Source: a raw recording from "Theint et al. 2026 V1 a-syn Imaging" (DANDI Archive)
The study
Thy1-jRGECO1a mice received alpha-synuclein pre-formed fibrils, which seed aggregates, or a control solution in primary visual cortex (V1), and were imaged awake through a cranial window over the following months. The authors ask how cortical alpha-synuclein pathology affects spontaneous and visually evoked activity, as a model of early Lewy body dementia.

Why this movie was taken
It is one of many recordings, here spontaneous activity in front of a black screen, 6 months after injection; the file does not say which injection this mouse got. The mouse is awake and head-fixed; upper layers of V1 are imaged. Left: jRGECO1a fluorescence, which brightens when neurons and their processes are active; it does not report aggregates. Right: same field, dF/F against each pixel's 30th percentile in this clip, 0% black to +66% white; faint flickering grain is photon noise. Pixels 1.1 µm, each panel about 410 µm wide. Imaged at 10 Hz, 4 raw frames averaged, so 0.4 s per frame; 0 to 59.6 s, an excerpt (raw frames 483-1082 of 3000). Frames are rigidly aligned and smoothed; motion in depth remains and bleaching is uncorrected. No stimulus events are recorded.

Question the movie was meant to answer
Which cells or processes in this field change in brightness without patterned visual stimulation, when, how often, and how far together?

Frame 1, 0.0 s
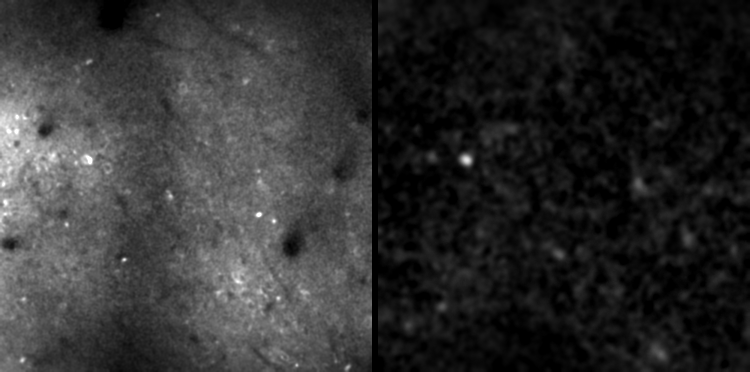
This is a patch of upper-layer visual cortex in an awake mouse, where excitatory neurons sit in a dense felt of dendrites and axons (neuropil) threaded by blood vessels. When a neuron fires, calcium enters through voltage-gated channels and binds jRGECO1a. The sensor brightens within tens of milliseconds, and in Thy1-jRGECO1a mice half of the signal is gone 0.1-0.2 s after a response ends [PMC6181368]. A brief burst can therefore nearly vanish between two 0.4 s frames, and longer signals mean continued or repeated firing. In other studies, awake cortex without patterned input stays active, driven by recurrent circuits, thalamic input and arousal. The recording asks whether that ongoing activity is sparse or shared, in a cortex that may or may not carry seeded alpha-synuclein.

At this moment activity is sparse. One soma beside the brightest neuropil stands out in dF/F and matches a bright ring-shaped cell in the raw image, the ring reflecting sensor kept out of the nucleus. Its calcium is raised, but whether it is rising or falling cannot yet be told. A few other sites are faintly elevated, while the neuropil is near baseline. Several compact bright spots in the raw image show no dF/F signal, so their brightness is steady. They are probably unresponsive sensor accumulated in lysosomes, as described for this line [PMC6181368]. Dark holes and bands are probably vessels and their shadows.

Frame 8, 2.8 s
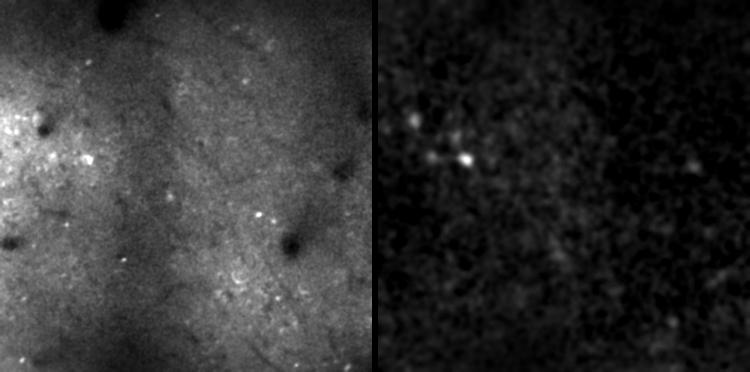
The brightest soma beside the bright neuropil was on its way down at the start: its calcium signal fell by 0.4 s and was close to its surroundings by 0.8-1.2 s. It stayed quiet until about 2.4 s, then brightened sharply again at 2.8 s, which suggests two separate bouts of firing roughly 3 s apart.

In between, a ring-shaped neuron across the dark vertical band began to brighten by 0.8 s, peaked near +60% at 1.2 s, was halved at 1.6 s and had faded by 2.4 s. Because the sensor itself falls faster than that, this neuron probably kept firing sparsely as it ran down. Two cells near the brightest neuropil rose at 1.2-1.6 s. One dimmed but persisted, and is brighter again now, alongside the returning soma and weaker neighbours within about 70 µm. That local overlap could reflect shared input or chance. The soma looks filled now much as it did at 0.0 s, and showed only a sliver in between, so its appearance follows its calcium and is no sign of a depth shift.

Neuropil was faintly raised across the field until 1.6 s, then dropped, most clearly on the side away from these cells, probably waning synaptic and axonal activity. Somatic activity remains sparse and mostly staggered.

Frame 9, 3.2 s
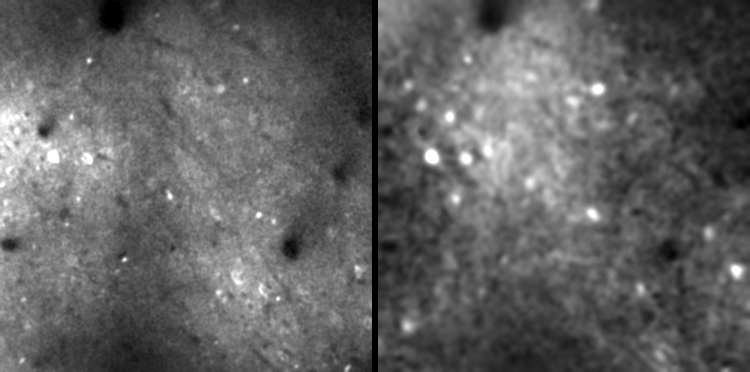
The local network switches from sparse, staggered firing to a widely shared rise within one 0.4 s step. Neuropil brightens across the whole field, by about a fifth on average and most strongly in a broad region spanning the dark vertical band and the tissue above it, and well over ten compact sites, probably mostly somata, stand out from it. The soma active at 2.8 s stays bright, and its faint neighbour is now one of the strongest. Other active sites lie more than 300 µm away.

Calcium rising in so many axons and dendrites at once suggests common drive, such as an arousal or movement-linked state change or a recurrent burst, but behaviour is not shown here. Running alone is not a sure explanation: in complete darkness most excitatory cells of mouse V1 responded little to locomotion [PMC5030095]. Movement in depth contributes too, since the fine structure of the raw image changes more here than at almost any other step, and a few steady spots across the band jump in brightness by about half. The steady spots as a group do not brighten in step with the tissue, which argues against a change of illumination. Whether the signal decays like a calcium transient will help separate activity from movement.

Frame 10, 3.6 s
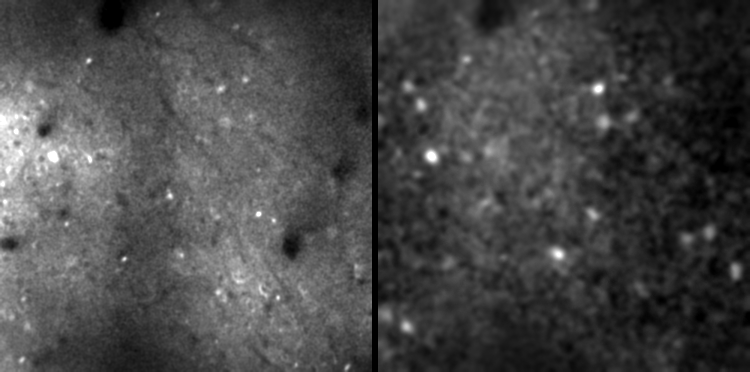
The shared surge loses almost half its strength within 0.4 s but does not end: neuropil is still well above its level at 2.8 s, most clearly around the dark vertical band, where the rise was strongest. Axons and dendrites are probably clearing calcium as the common drive weakens, because this sensor can lose most of its signal in one frame once firing stops [PMC6181368]; what remains implies that some drive continues.

Individual cells part ways. The soma that was active at 2.8 s drops to little more than its surroundings, leaving the same curved sliver it showed when quiet at 0.8 s, so it has probably stopped firing rather than left focus. Its neighbour, which joined only at 3.2 s, and a distant cell across the band stay strong, probably through continued firing. A compact cell below the band's far edge, not evident at 3.2 s, is now strongly raised in both panels, and a few weaker sites appear. Such staggered, cell-specific changes argue against a uniform brightness artefact, although the sharper dark band suggests that the tissue is also moving back in depth.

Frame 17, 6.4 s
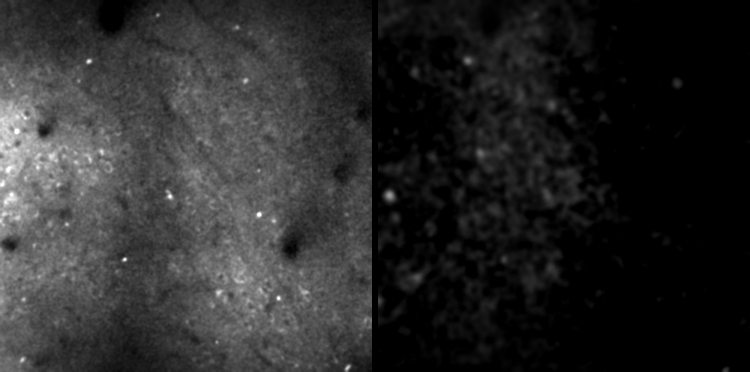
The network surges a second time and then falls nearly silent. Neuropil reaches a low at 4.0 s, brightens broadly by 4.4 s, stays near that peak through 5.2 s, strongest around the dark band and above it, then fades through 5.6 and 6.0 s to near baseline now. This stepwise decline is slower than the sensor's own decay, so shared drive probably waned gradually rather than stopping at once.

Somata take turns within the wave. The cell below the band's far edge bridges the lull and peaks at 4.4 s, joined by a neighbour about 70 µm away; at 4.8 s a cell beside the bright neuropil flares as the first one dims. The first cell is then strong again at 5.2 s, probably a second bout, and is nearly back at baseline only by 6.4 s. This staggered timing suggests that common excitation recruits different cells at different moments, though recurrent excitation could do the same.

The far side now sits at or below baseline while tissue around the band stays relatively brighter, as it has since 3.2 s, even in the lull at 4.0 s. A lasting tilt of the focal plane, or sustained local activity, could explain that difference. Fine structure hardly changes over the last step, so the quiet itself is probably real.

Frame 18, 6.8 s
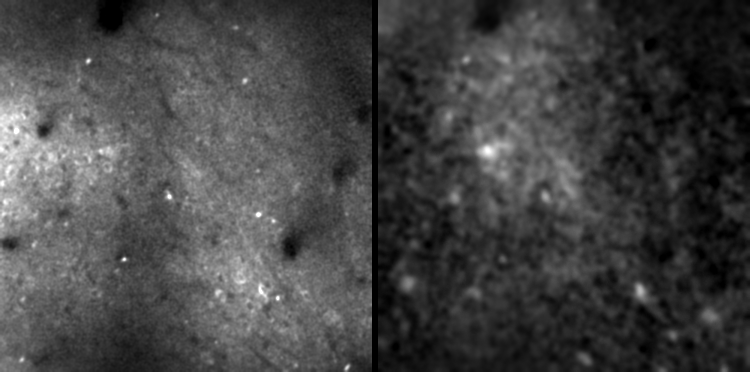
The network rises a third time, about 2 s after the peak of the second wave, so the quiet at 6.4 s was another short lull. Within 0.4 s neuropil brightens across most of the field, again most strongly around and above the dark band. That repeated pattern could mean the same population of axons and dendrites is being re-excited, but this region stayed relatively brighter through the lulls as well, so part of the pattern is a lasting offset rather than a new response.

The strongest site, between the bright neuropil and the band, overlaps the cell that flared at 4.8 s and had faded by 6.4 s, so the same neuron, or one touching it, is probably recruited again; its halo could be nearby processes or out-of-focus cells. Meanwhile the soma that led at 6.4 s at the outer edge of the bright neuropil falls back, and separate sites across the band light up. Some participants therefore return from wave to wave while others change.

Depth movement probably contributes: an angular bright profile and thin dark lines appear across the band, and the fine structure changes more than usual for one step.

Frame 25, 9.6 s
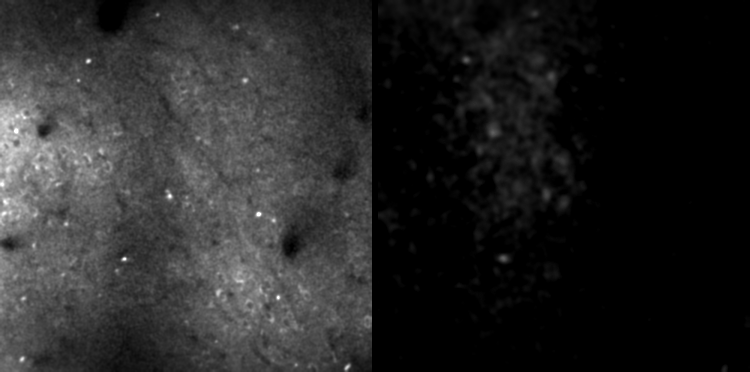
The third wave peaks at 7.2 s and then hands over to a few cells before the network falls quieter than after either earlier wave. Neuropil is brightest around and above the dark band, drops by 8.0 s, holds a low plateau until 8.8 s and only then falls away. That plateau is far longer than the sensor's decay, so some shared drive probably lasted until about 8.8 s.

Individual somata peak later than the neuropil. At 7.6 s a row of cells flares between the bright neuropil and the band; the strongest, level with its surroundings at 7.2 s, drops sharply by 8.0 s but leaves a fading trace, as a calcium transient would. Another, ring-shaped in the raw image, dims and then is strong again at 8.8 s, probably a second bout of firing. By then several cells across the band are also raised, including one at the field's edge, more than 250 µm away.

By 9.6 s only weak signal remains around the band and the far side is below baseline. The rings look as they did in the lull at 6.4 s and fine structure barely changes, so the tissue has probably returned to its usual depth and the silence is largely real.

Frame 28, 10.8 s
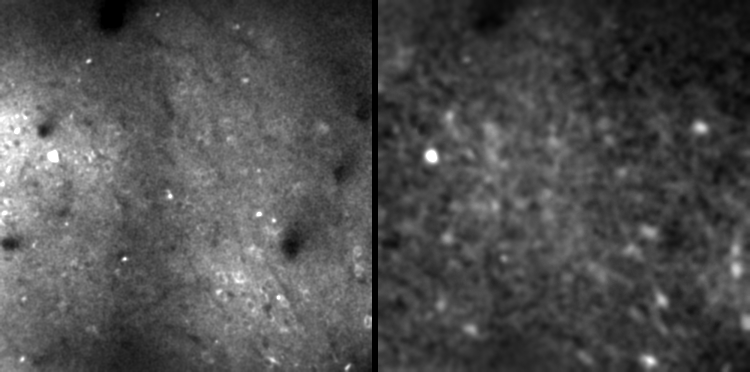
The network deepens its silence until 10.0 s, then rises a fourth time, with neuropil brightening across nearly the whole field by 10.4 s and further by 10.8 s. Earlier waves centred on the dark band; this one is more even and includes the far side, which could mean broader excitation of axons and dendrites. The steady spots do not dim as the tissue brightens and fine structure changes only a little more than usual, so a focus shift is probably a minor part of the rise.

Individual neurons give firmer evidence of firing. A soma at the edge of the bright neuropil, dark in dF/F at 10.0 s, appears at 10.4 s and reaches the top of the scale at 10.8 s, probably as a burst of spikes keeps adding calcium. It lies where a soma stayed strong at 3.2-3.6 s, so the same neuron has probably joined more than one wave. A cell about 300 µm away, with several others near the far edge, emerges mainly in the second step. Such staggered recruitment fits shared drive acting on cells of differing excitability, though some of these cells may simply have moved into focus.

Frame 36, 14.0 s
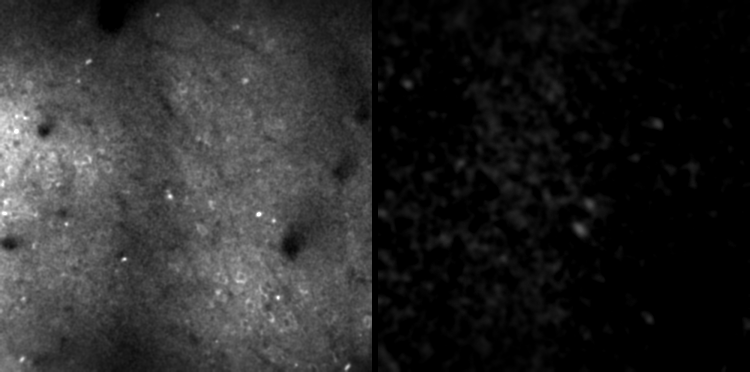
The network runs down in uneven pulses rather than one smooth decay: neuropil dips at 11.2 s, rises broadly again by 12.0 s, is weaker through 12.4-13.6 s, and is almost silent now. Common drive is probably still fluctuating, but recruiting less activity than at 12.0 s.

Individual somata again take turns. The soma that led at 10.8 s is still raised at 11.2 s and gone by 11.6 s, as when firing stops and calcium clears. A ring-shaped cell across the band appears at 11.6 s and is strongest at 12.0 s, when another soma about 180 µm away, at the near side above the bright neuropil, flares. The near-side soma stays bright at 12.4 s while neuropil falls, then decays to a faint trace, good evidence of its own firing. The ring-shaped cell fades within 0.4 s, but its dark nucleus can still be made out, so its calcium probably fell rather than the cell leaving focus.

The final drop removes neuropil signal across the field within 0.4 s, and a near-side cell brightened at 13.6 s disappears with it. The sensor can clear that fast in this line [PMC6181368], and fine structure stays unchanged, so drive to axons, dendrites and somata probably stopped together. Two neighbouring sites remain faintly raised across the band.

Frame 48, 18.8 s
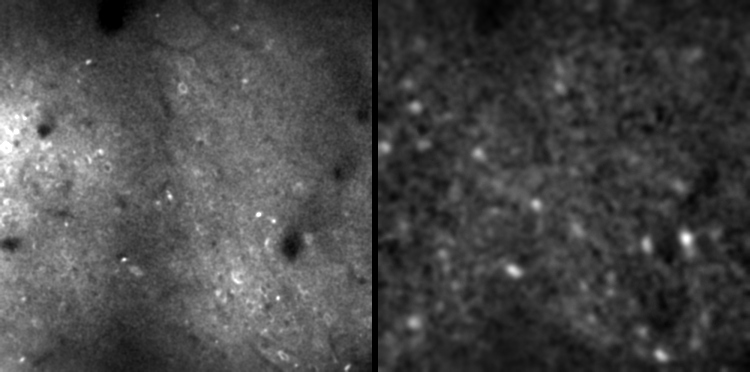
The network recovers from its near-silence in two steps, and neuropil and many somata rise together at 18.8 s. Activity first rebuilds at 15.2-16.4 s, with a moderate shared peak at 16.0 s that recruits scattered cells, collapses by 17.2 s, returns as an even rise by 18.0 s, then surges with more than ten compact sites spread over 300 µm.

Two sites recur: an elongated profile at the dark band and a cell just beyond the large vessel hole both brighten at 15.6 s and again, more strongly, at 18.8 s; the vessel-side cell peaks at 16.0 s in the first episode. Repeated recruitment by shared drive would explain this. A ring-shaped cell above the band and the elongated profile also become visible in the raw image at both times, which could be their rising calcium or a return of the tissue to the same depth.

At 17.2 s the far side is well below baseline, but fine structure matches the neighbouring frames, so this silence is probably real inactivity. Two cells near the bright neuropil stay raised through it and fade by 18.0 s, more likely their own firing.

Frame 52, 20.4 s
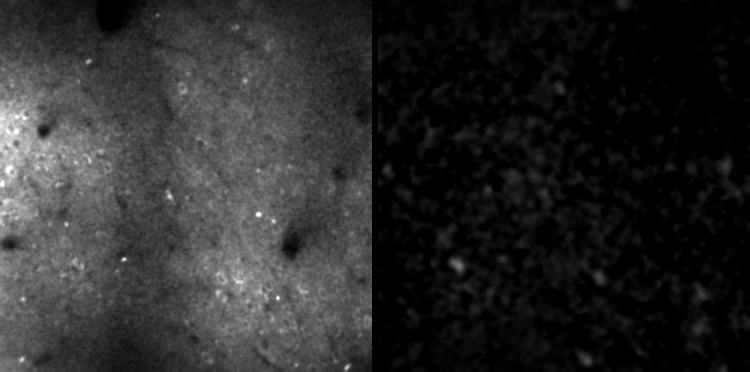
The surge outlasts most of the cells that marked its start, then gives way to another near-silence. Neuropil stays raised through 19.6 s, weakens at 20.0 s and is close to baseline at 20.4 s, so shared excitation of axons and dendrites probably persisted for about a second while different somata came and went.

The strongest sites of 18.8 s dim by 19.2 s, when the ring-shaped cell above the band brightens. At 19.6 s a near-side cell below the bright neuropil takes over, and at 20.0 s its neighbour about 35 µm away. This neighbour dims by 20.4 s while its outline stays visible in the raw image, which fits falling calcium. A cell at the field's upper edge rises and fades over 19.2-20.4 s, also like a calcium transient.

The elongated profile dims within 0.4 s to thin strands at the same place; falling calcium could do this, or a small focus change. The last drop again takes the far side below baseline, but the fine structure of the tissue does not change with it, so axons and dendrites have probably fallen quiet across the field.

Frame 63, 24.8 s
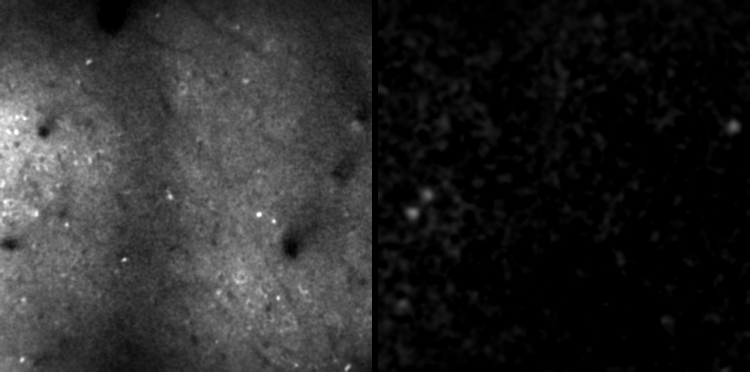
The network alternates between brief shared activation and near-silence, while small groups of neurons fire on their own schedules. An elongated profile and the ring-shaped cell above the dark band are raised from 20.8 s, weaker by 22.0 s and gone by 22.4 s. That fade is slower than the sensor alone allows, so these cells probably kept firing at a falling rate. At 21.6-22.0 s two neighbouring ring-shaped cells about 15 µm apart are bright together, perhaps through shared input.

Neuropil then drops at 22.4 s, is broadly raised at 23.2 s, when a soma beside the brightest neuropil leads, and is almost wholly dark at 24.0 s. Even the near side now falls below baseline. The rings look the same as in the earlier quiet moments, so depth movement is not needed to explain this trough. That soma remains faintly raised and a cell about 30 µm away is brighter than it, more likely local firing. By 24.8 s both have faded, and two other cells nearby are active, with one more than 350 µm away at the field's edge: sparse firing without a shared wave.

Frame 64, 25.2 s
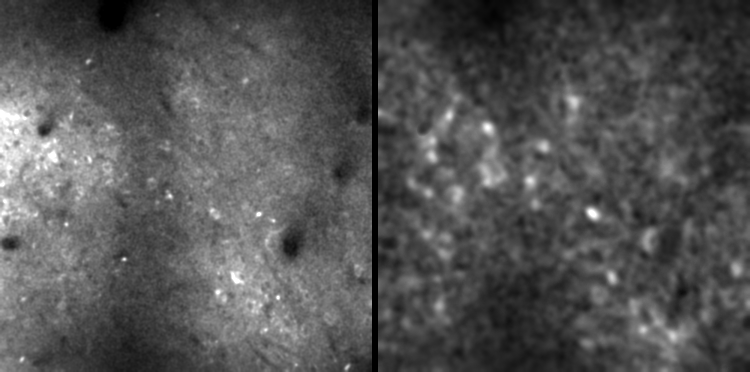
The network switches within 0.4 s from a few active cells to a field-wide rise, as at 3.2 s and 18.8 s. Neuropil brightens on both sides of the dark band, and more than fifteen compact sites spread over about 350 µm stand out, consistent with shared drive to many axons, dendrites and somata. The strongest, a soma-sized site just beyond the band, was at baseline at 24.8 s and now also appears in the raw image. A soma at the edge of the bright neuropil that joined the waves at 3.2 and 10.8 s is active again.

The cells that led at 24.8 s do not lead this wave: the one at the far edge no longer stands out, and the pair near the bright neuropil is barely distinguishable.

Focus has clearly moved too, because the fine structure of the raw image changes more in this step than in any other so far. Ring-shaped cells above the band blur, and a crescent appears against a vessel hole, perhaps a cell or the vessel's margin entering the plane. Some apparent recruitment is therefore probably structures coming into view. The steady spots as a group keep their brightness, so the overall rise is not a change of illumination.

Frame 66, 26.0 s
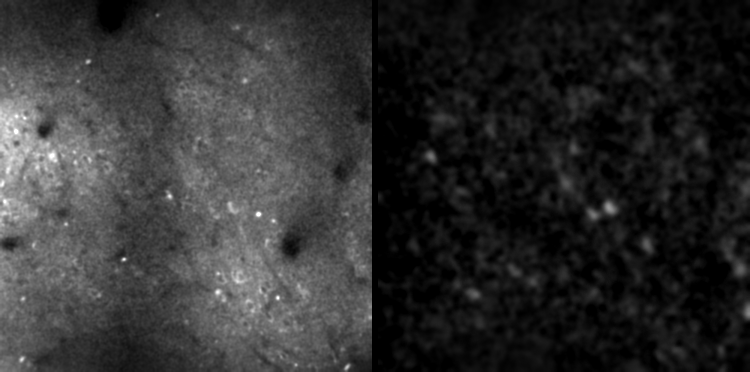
The shared rise collapses within 0.8 s, and the network ends nearly silent with only a few cells still raised. Neuropil keeps about three quarters of its rise at 25.6 s, with many compact sites still visible, and drops close to baseline at 26.0 s. Common drive to axons and dendrites therefore probably lasted at least into the second frame and then stopped, since the sensor alone would have lost most of its signal by 25.6 s.

A few cells follow their own time course. The strongest site beyond the band holds through 25.6 s and then falls to a weak trace, while a soma beside the bright neuropil keeps its signal as its surroundings dim, then fades. Both are better evidence of firing than sites that vanished at once. The crescent against the vessel hole condenses into a soma-sized spot, so a cell now seems likelier than the vessel's margin.

A cell about 20 µm from the strongest site brightens late, but its ring-shaped outline also emerges in the raw image, which could be focus or its own calcium. The rings are generally crisp again, so the tissue has probably moved back to its usual depth after the surge.

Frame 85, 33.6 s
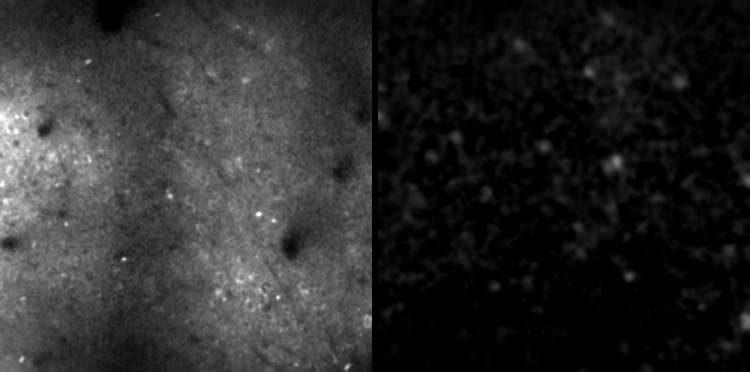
The network fires mainly in small local groups, interrupted by two moderate shared rises. Several cells within about 70 µm near the far corner brighten together at 27.2 s, when neuropil is broadly raised, and are largely gone by 28.4 s. A group on the near side, below the bright neuropil, is then active in turn from 28.0 to 30.4 s. Such clustering could reflect shared local input, or neighbours entering focus together.

At 30.4 s one near-side cell reaches the top of the scale while the field is nearly silent, clear evidence of firing on its own. Within 0.4 s neuropil then brightens on both sides of the band, about as strongly as at 27.2 s, with more than twenty scattered sites. As that wave wanes, the ring-shaped cell above the band, whose outline was already visible at 29.6 s with little dF/F, peaks at 31.2 s and fades by 32.4 s. At 32.8 s the near side brightens briefly and two cells more than 150 µm apart flare, but the fine structure also changes abruptly, so movement probably contributes.

By 33.6 s a cell beyond the band and one at the far edge stand out among scattered faint sites, and the lower tissue is below baseline.

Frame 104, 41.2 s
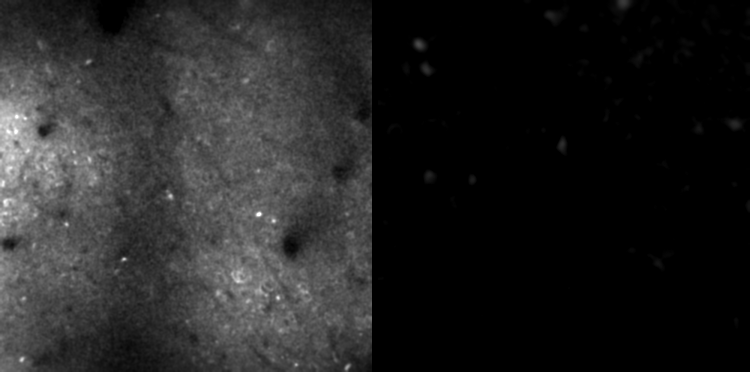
The network goes from near-silence to local firing, then a brief shared surge, and back. One cell below the bright neuropil is raised at 34.8 s, and the field is almost dark until 35.6 s. Axons and dendrites brighten modestly at 36.0 s. At 38.0 s the far side and many cells flare together, with more than forty compact sites across most of the field, and by 38.4 s almost everything has gone. The fine structure differs more from the quiet frames here than at any other moment, so movement in depth probably adds to this burst; yet firing is also likely, because several of the cells keep a weak signal afterwards.

A ring-shaped neuron in the cluster below the band provides some of the clearest firing. It flares before the surge at 37.2 s, stays strong through 38.0 s, is quiet by 39.6 s and flares again at 40.0-40.4 s, with its ring still visible at 41.2 s when its signal is gone. A cell about 185 µm away, at the band's near edge, is strong at 38.0 s together with it, then again alone at 38.8-39.2 s. The two can therefore be recruited together or separately.

Neuropil is silent at 38.4, 39.6 and 41.2 s. The usual ring-shaped cells stay in view, so these are probably real pauses.

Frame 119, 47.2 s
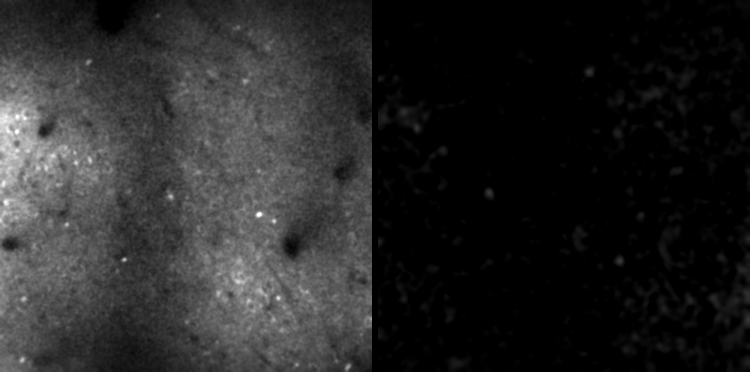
A local group of neurons leads, and the broadest rise comes about 2 s later. At 42.0-42.4 s at least four cells spread over about 120 µm around the large vessel hole and the ring cluster are strong, while neuropil is modestly raised, more on the far side. One matches the ring that was visible without dF/F signal at 41.2 s, the neuron that burst at 40.0 s; by 43.2 s its signal has gone but its ring remains, so calcium really rose and cleared. The cell beside the vessel drops at 42.8 s, recovers at 43.2 s and is raised once more at 44.4 s, probably repeated firing rather than slow clearance.

A ring-shaped neuron about 200 µm away lights up at 43.2 s, holds at 43.6 s and is a little dimmer at 44.0 s, when neuropil is broadly raised on both sides of the band. This order could mean shared drive building after local firing, but the cluster's rings blur at 44.0 s, so focus contributes.

Near-silence follows from 45.2 s and deepens to the lowest point so far at 46.8 s. In it the ring-cluster neuron alone flares at 45.6 s. The quiet image matches earlier quiet moments, so depth movement is not needed to explain it. By 47.2 s, far-side neuropil recovers faintly.

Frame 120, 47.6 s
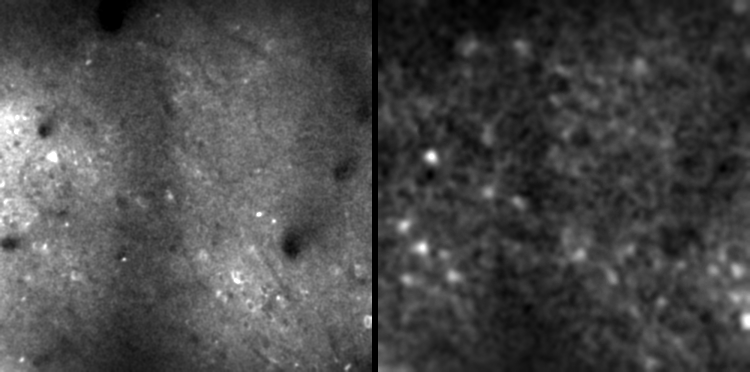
The network jumps from near-silence to another field-wide rise within 0.4 s, extending the faint far-side recovery of 47.2 s. Neuropil brightens on both sides of the dark band, and more than ten compact sites stand out, so many axons, dendrites and somata probably receive shared excitation, as at 25.2 s.

The strongest cells are almost 400 µm apart: a filled soma beside the bright neuropil and a ring-shaped cell at the far edge, both barely raised 0.4 s earlier. Each has several active neighbours, in a group below the bright neuropil and another along the far edge, so local inputs may add to the common drive. The ring cluster below the band is only modestly raised, although one ring there is conspicuous in the raw image.

The far-edge ring was already visible at 46.8 and 47.2 s without a strong signal, so its flare is probably firing rather than a cell entering focus. The filled soma had no clear outline just before, so it could be either. Depth movement contributes somewhere, because fine structure changes sharply in this step, but the steady spots as a group do not dim.

